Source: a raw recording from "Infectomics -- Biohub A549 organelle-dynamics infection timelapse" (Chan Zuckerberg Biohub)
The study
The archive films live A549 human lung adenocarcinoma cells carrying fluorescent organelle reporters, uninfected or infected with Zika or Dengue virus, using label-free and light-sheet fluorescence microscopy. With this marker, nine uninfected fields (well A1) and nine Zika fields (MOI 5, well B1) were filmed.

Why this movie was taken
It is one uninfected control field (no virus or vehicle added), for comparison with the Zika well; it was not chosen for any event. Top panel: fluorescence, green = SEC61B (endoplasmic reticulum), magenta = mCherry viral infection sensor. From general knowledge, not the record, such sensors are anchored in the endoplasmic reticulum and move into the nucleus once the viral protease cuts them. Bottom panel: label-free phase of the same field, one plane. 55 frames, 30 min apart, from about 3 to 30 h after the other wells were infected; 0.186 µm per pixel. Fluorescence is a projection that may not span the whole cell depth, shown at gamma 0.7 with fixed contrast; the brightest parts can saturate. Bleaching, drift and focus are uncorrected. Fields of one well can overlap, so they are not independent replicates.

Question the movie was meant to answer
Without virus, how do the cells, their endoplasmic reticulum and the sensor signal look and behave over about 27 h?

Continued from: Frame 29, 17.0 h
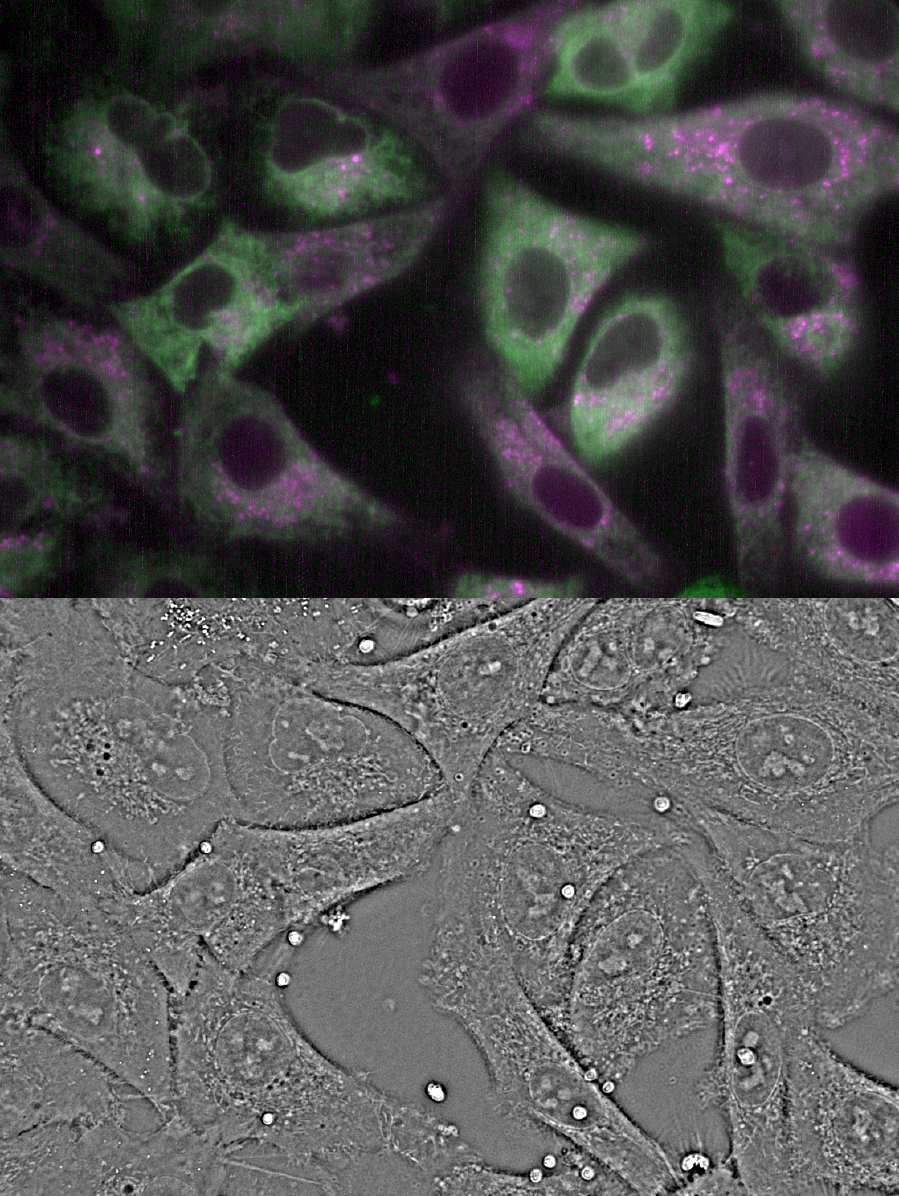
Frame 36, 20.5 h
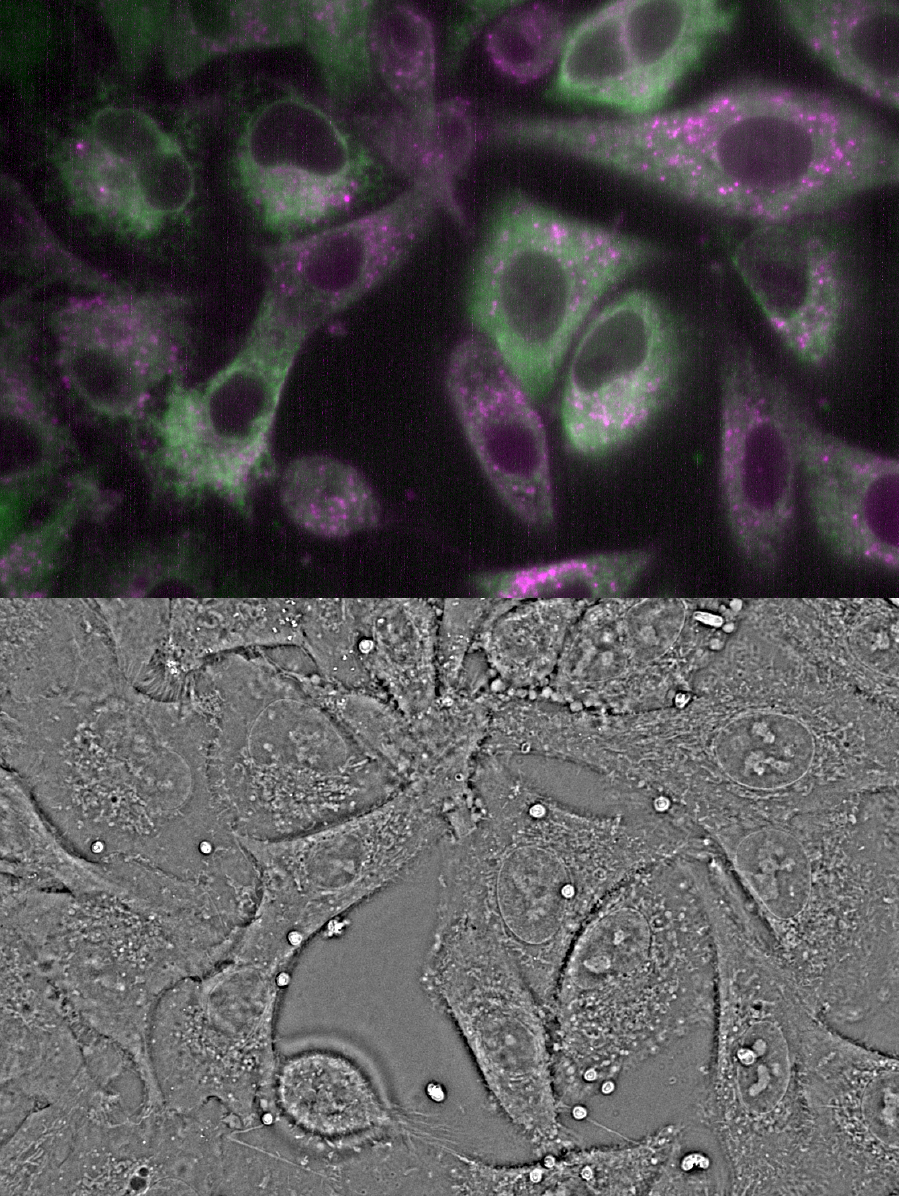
Two more uninfected cells are in or passing through division. The cell beside the binucleate one retracted its broad body by 19.0 h and had rounded by 19.5 h. From 20.0 h two small cells stand in its place, probably daughters, although the crowded upper edge hides their origin. Both show small ER-bounded nuclei by 20.5 h, and a thin, sensor-positive lobe spreads below them.

The cell spread across the lower gap narrowed to a spindle by 20.0 h, then collapsed within 30 min to a compact body on retraction fibres. Its nuclear outline is gone, and ER and puncta occupy that area, so it is probably entering mitosis. Its nuclear haze held, and even rose slightly, through 19.0 h as the nucleus shrank in outline, then fell by nearly half by 20.0 h, when the nuclear area was irregular but the cell still spindle-shaped. Envelope breakdown just before rounding would release a soluble pool in this way.

This rounding partly reopens the gap I described as closing. The SEC61B-rich cell advanced toward the vacated side behind a fan-shaped, ER-rich front, carrying its nucleus about 18 µm. The trio's lower daughter retracted its long process and became compact.

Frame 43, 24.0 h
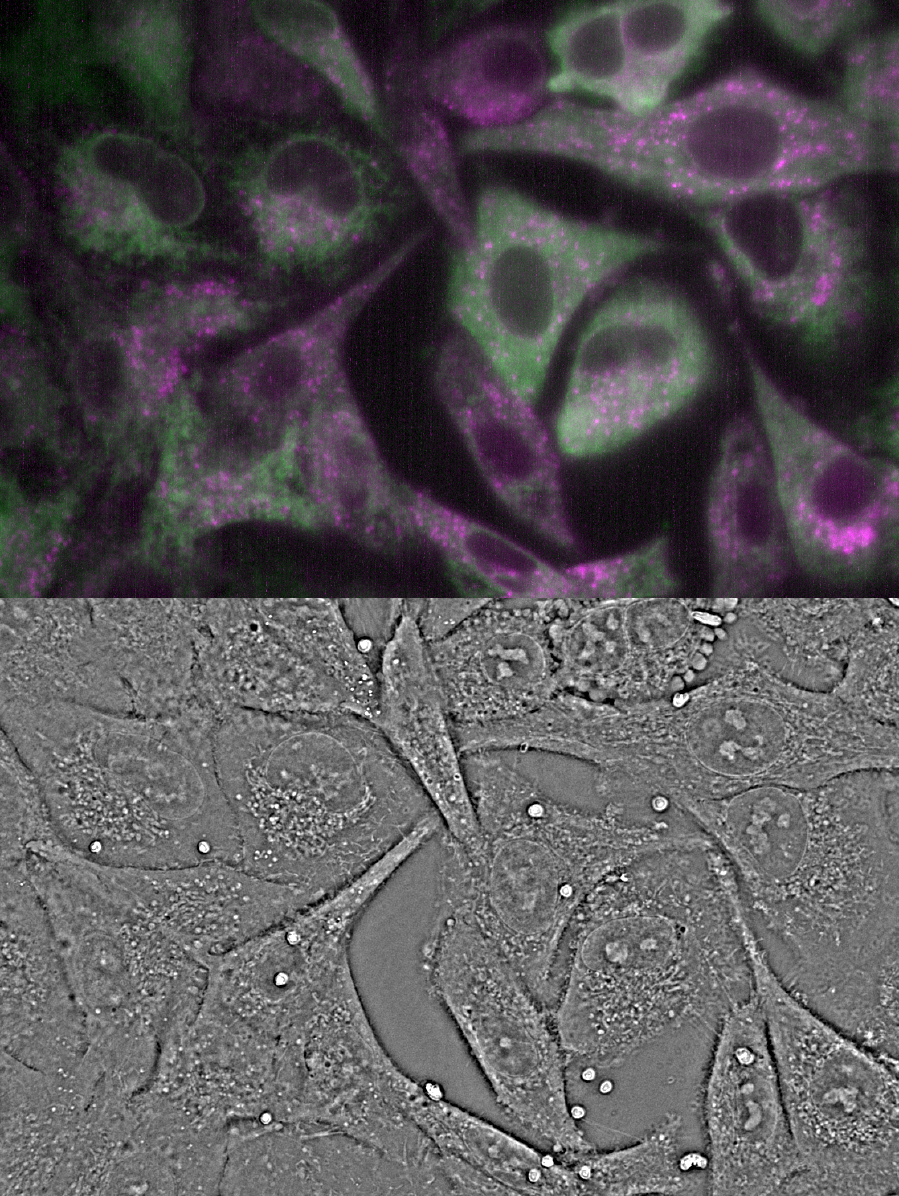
The rounded cell in the lower gap has divided, confirming the mitosis suspected earlier. Two small, separate bodies replace it by 21.0 h, one beneath the SEC61B-rich cell and one nearer the lower edge. The outer sister has a distinct nucleus by 22.0 h and elongates along the lower margin, while the inner one spreads with a hazy nucleus by 23.0 h. So haze lost as the envelope broke down returned after mitosis without virus, again with the puncta still cytoplasmic.

The SEC61B-rich cell sends a thin process between the sisters by 22.0 h and then overlaps the inner one, which probably blurs its own nucleus. Together they form a smooth, concave edge around the remaining gap, as expected for contractile cells anchored at its ends.

The suspected upper-edge daughters diverge: one becomes a spindle, while the other flattens around a strongly hazy nucleus. At the upper-right corner, a cell draws in by 21.0 h and is round on retraction fibres by 21.5 h, and two rounded bodies at 22.0 h suggest another division, partly out of view. The lower bright cell's nucleus is again deeply indented by its ER-rich cytoplasm.

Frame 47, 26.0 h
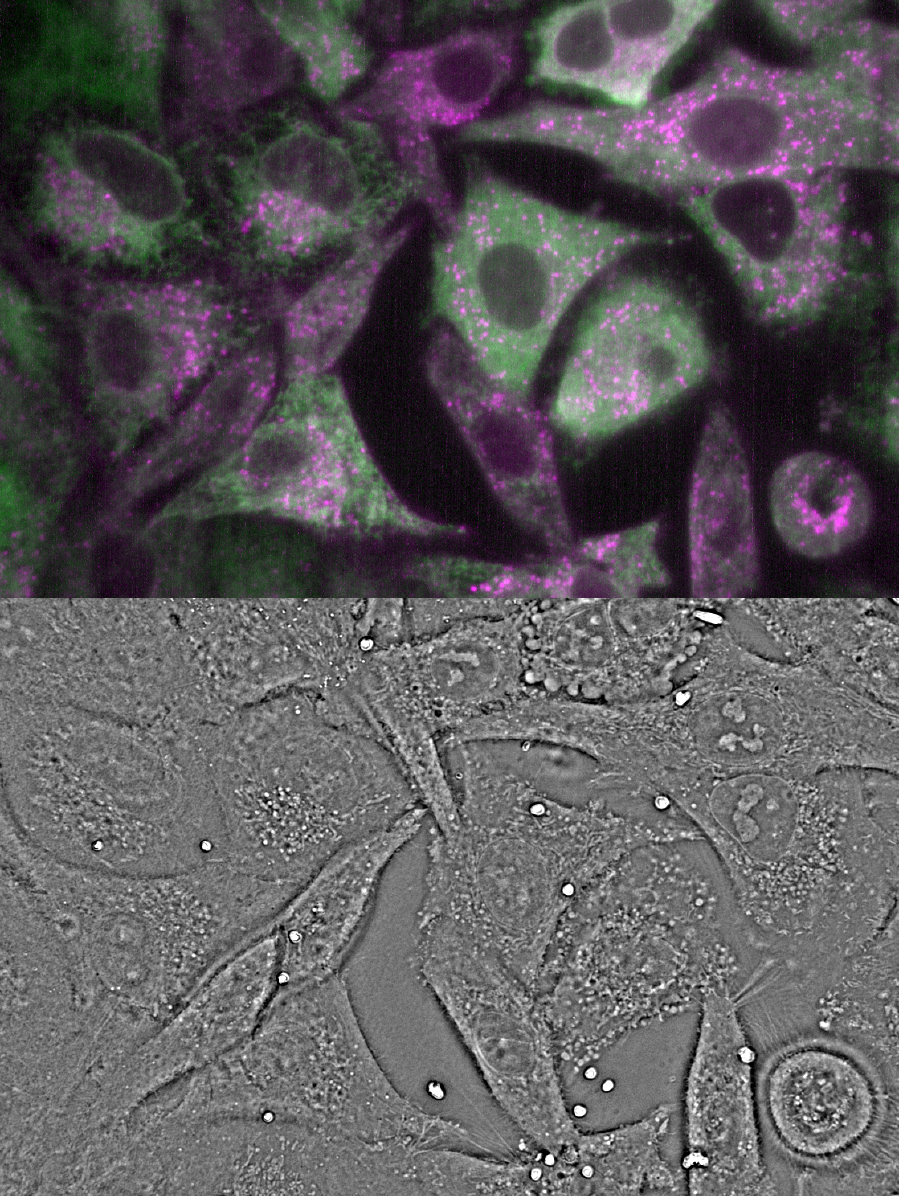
The lower-right cell is entering mitosis, and it gives the clearest view so far of how the nuclear sensor haze is lost. At 25.0 h it has a strongly hazy nucleus and a long process. By 25.5 h the haze is gone and the nuclear outline is irregular, although the cell is still spread, so envelope breakdown probably released a soluble sensor pool before rounding. By 26.0 h it is a sphere with retraction fibres, its puncta forming a horseshoe around an ER-poor area, perhaps the chromosomes or spindle.

The sheet left of the gap contracts from 25.0 h into two narrow, abutting bodies, probably by retraction, since no rounding was seen. This unmasks the SEC61B-rich cell's nucleus, supporting the earlier overlap.

The constricted upper-left nucleus has become a smoother oval, so even deep lobing is reversible. The lower bright cell's nucleus is increasingly obscured, probably by overlying ER, as the cell stays spread. The binucleate cell persists.

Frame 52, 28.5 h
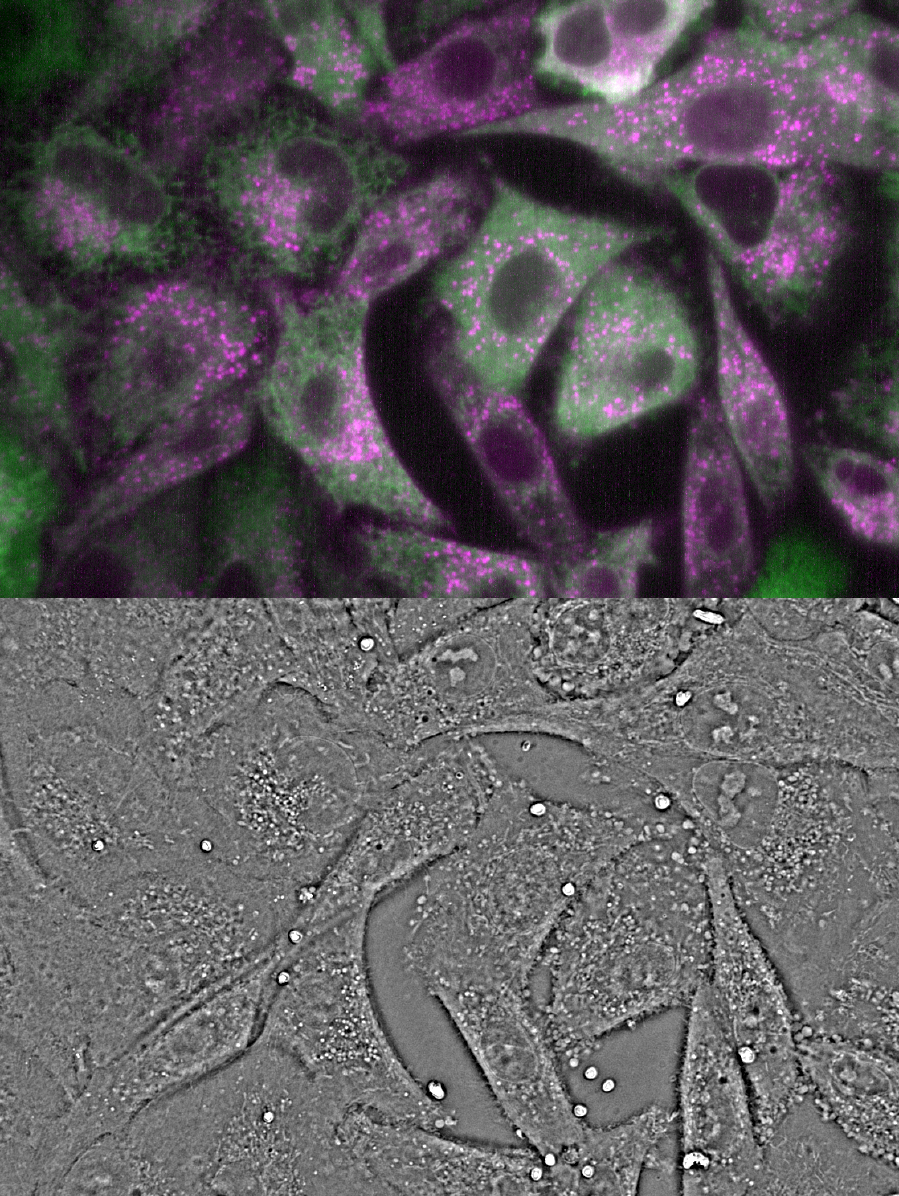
The lower-right cell has divided, completing the mitosis that began with loss of its nuclear sensor haze. Two compact daughters replace the sphere by 26.5 h, each with clustered puncta. Small nuclear profiles with a faint haze emerge by about 27.5 h and are clearer at 28.5 h, so the soluble sensor pool probably re-entered rebuilt nuclei, again without virus. Respreading is unequal. The inner daughter sends a thin process up along the open substrate from 27.5 h and becomes a long spindle within an hour, while its sister flattens near the field edge.

Left of the gap, the upper narrow body moves upward and broadens between its neighbours as a process from above withdraws. The SEC61B-rich cell fills the vacated space, keeping the gap's edge smooth and concave. The lower bright cell's nuclear profile fades at 26.5 h, then returns, supporting overlying ER rather than nuclear breakdown. The right-hand upper-left sister's nucleus is indented again around its puncta-rich cytoplasm.

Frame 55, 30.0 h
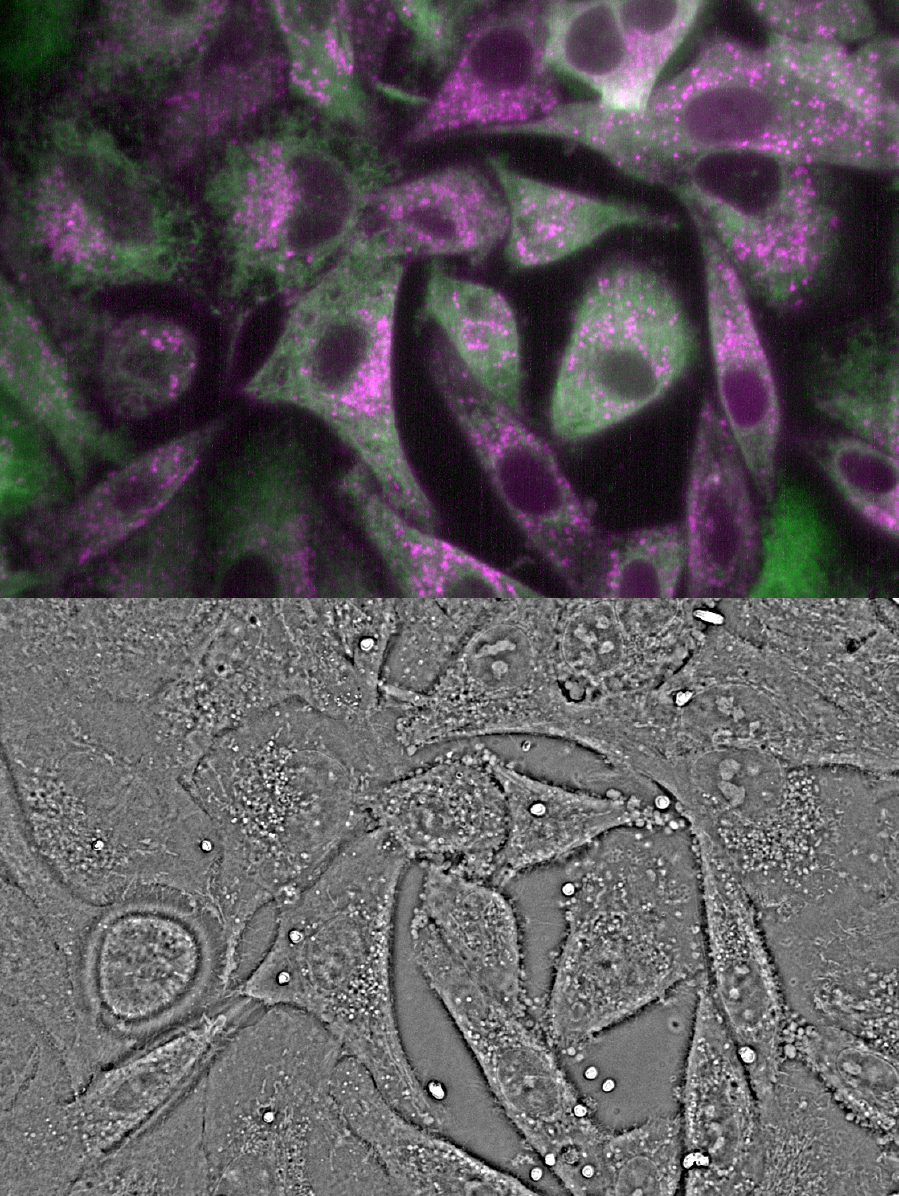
The upper cell of the long-followed bright pair has divided within about 1.5 h. At 28.5 h it is spread with a smooth nuclear outline. By 29.0 h it has contracted, and a smaller, irregular area excludes SEC61B, probably chromosomes after envelope breakdown. At 29.5 h its surface breaks into ragged, ER- and puncta-filled blebs, which alone could suggest death. Two intact, already spreading bodies at 30.0 h instead favour vigorous cortical blebbing around cytokinesis. Both inherit puncta, but their nuclei are not yet clear.

The flat, puncta-rich cell below the upper-left sisters becomes a sphere between 29.5 and 30.0 h, loses its nuclear outline and exposes surrounding substrate. It is probably entering mitosis, but the movie ends before division.

The inner lower-right daughter's nuclear haze has strengthened as its nucleus enlarged. Thus, across 27 h, uninfected cells kept migrating and dividing, ER organisation recovered after mitosis, and nuclear sensor haze varied without virus while most puncta stayed cytoplasmic. Haze alone therefore cannot indicate infection.

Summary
Uninfected A549 cells kept migrating and dividing from 3 to 30 h, turning sparse groups into a more crowded but still gapped layer. SEC61B marks an ER that fills the cytoplasm, thins toward the margins and forms nuclear rims. At mitosis the cells rounded on retraction fibres, lost their nuclear outlines, and rebuilt ER-bounded nuclei, respreading within about one to a few hours. Five divisions were well supported: the upper-left cell (5.5–7 h), the dim trio cell (7.5–8.5 h), the lower-gap cell (20–22 h), the lower-right cell (25.5–27.5 h) and one of the bright pair (29–30 h). A left-margin division at 4 h is probable. One upper-edge cell left retraction fibres at 5.5 h, returned with two nuclei and kept both, perhaps after failed cytokinesis. Others were cut off by the field edge, and one rounded cell remained unresolved at 30 h.

The sensor stayed mainly in cytoplasmic puncta, probably lysosomes or aggregates. Many nuclei also held a faint haze, which fell as the envelope broke down and returned in several daughters, as expected of a soluble pool. Cells entered, bridged and partly reopened the central gap, probably by alternating protrusion, adhesion and contraction.

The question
This movie answers it clearly for appearance and behaviour in one field, and partly for the sensor. The cells remained motile and kept dividing; no lasting death or ER collapse was evident, although late blebbing briefly resembled death. ER recovery after mitosis is clearest at 8.0–10.0 h and 25.0–28.5 h. Puncta stayed mostly cytoplasmic, but nuclear haze was common (3.0, 8.0, 14.0, 24.0 h), so faint haze alone cannot indicate infection. The interphase nuclei measured here reached about 0.4–0.8 of the surrounding cytoplasmic sensor signal. In one Zika field, seven clearly positive nuclei measured at 17.5 and 25 h instead exceeded it, 1.3–2.6-fold, so nuclei outshining their cytoplasm are the better sign. These are few, hand-picked nuclei; a threshold needs all fields, with bleaching and focus corrected.

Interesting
1. Nuclear sensor haze falls at envelope breakdown and returns in daughters (7.0–10.0 h, 19.0–23.0 h, 25.0–28.5 h). In three followed cells the signal in the nuclear area dropped by about half. I am fairly confident of the cycle, but not of its source. Virus-independent cleavage or free mCherry could explain it: mCherry can be cut from fusion proteins in lysosomes (PMC3931630), and free mCherry enters HeLa nuclei (PMC13399571). A similar dengue reporter did not translocate in mock-infected cells (PMC9640912). A non-cleavable sensor, mCherry blots and a chromatin marker would test this.

2. Interphase nuclei became indented or lobed around ER- and puncta-rich cytoplasm, and some rounded again (upper-left sisters 14.0–26.0 h; bright pair 5.5–10.0 h). The reversible shape change is fairly certain; pressure from centrosomal or cytoskeletal structures is a guess. Centrosome, microtubule and lamin labels, with nocodazole or myosin inhibition, would test it.

3. Sensor puncta look more prominent relative to SEC61B late (3.0 versus 30.0 h). SEC61B signal itself fell, by more than half in one tracked cell by 15 h, faster than the sensor, and detectable puncta jumped between 24.0 and 24.5 h, when sharpness also changed here and in two other uninfected fields. Bleaching and focus therefore explain part of it. ER turnover delivering acid-resistant mCherry to lysosomes remains possible, with low confidence. Lysosome labelling, bafilomycin, autophagy-deficient cells and sparser imaging would separate these.

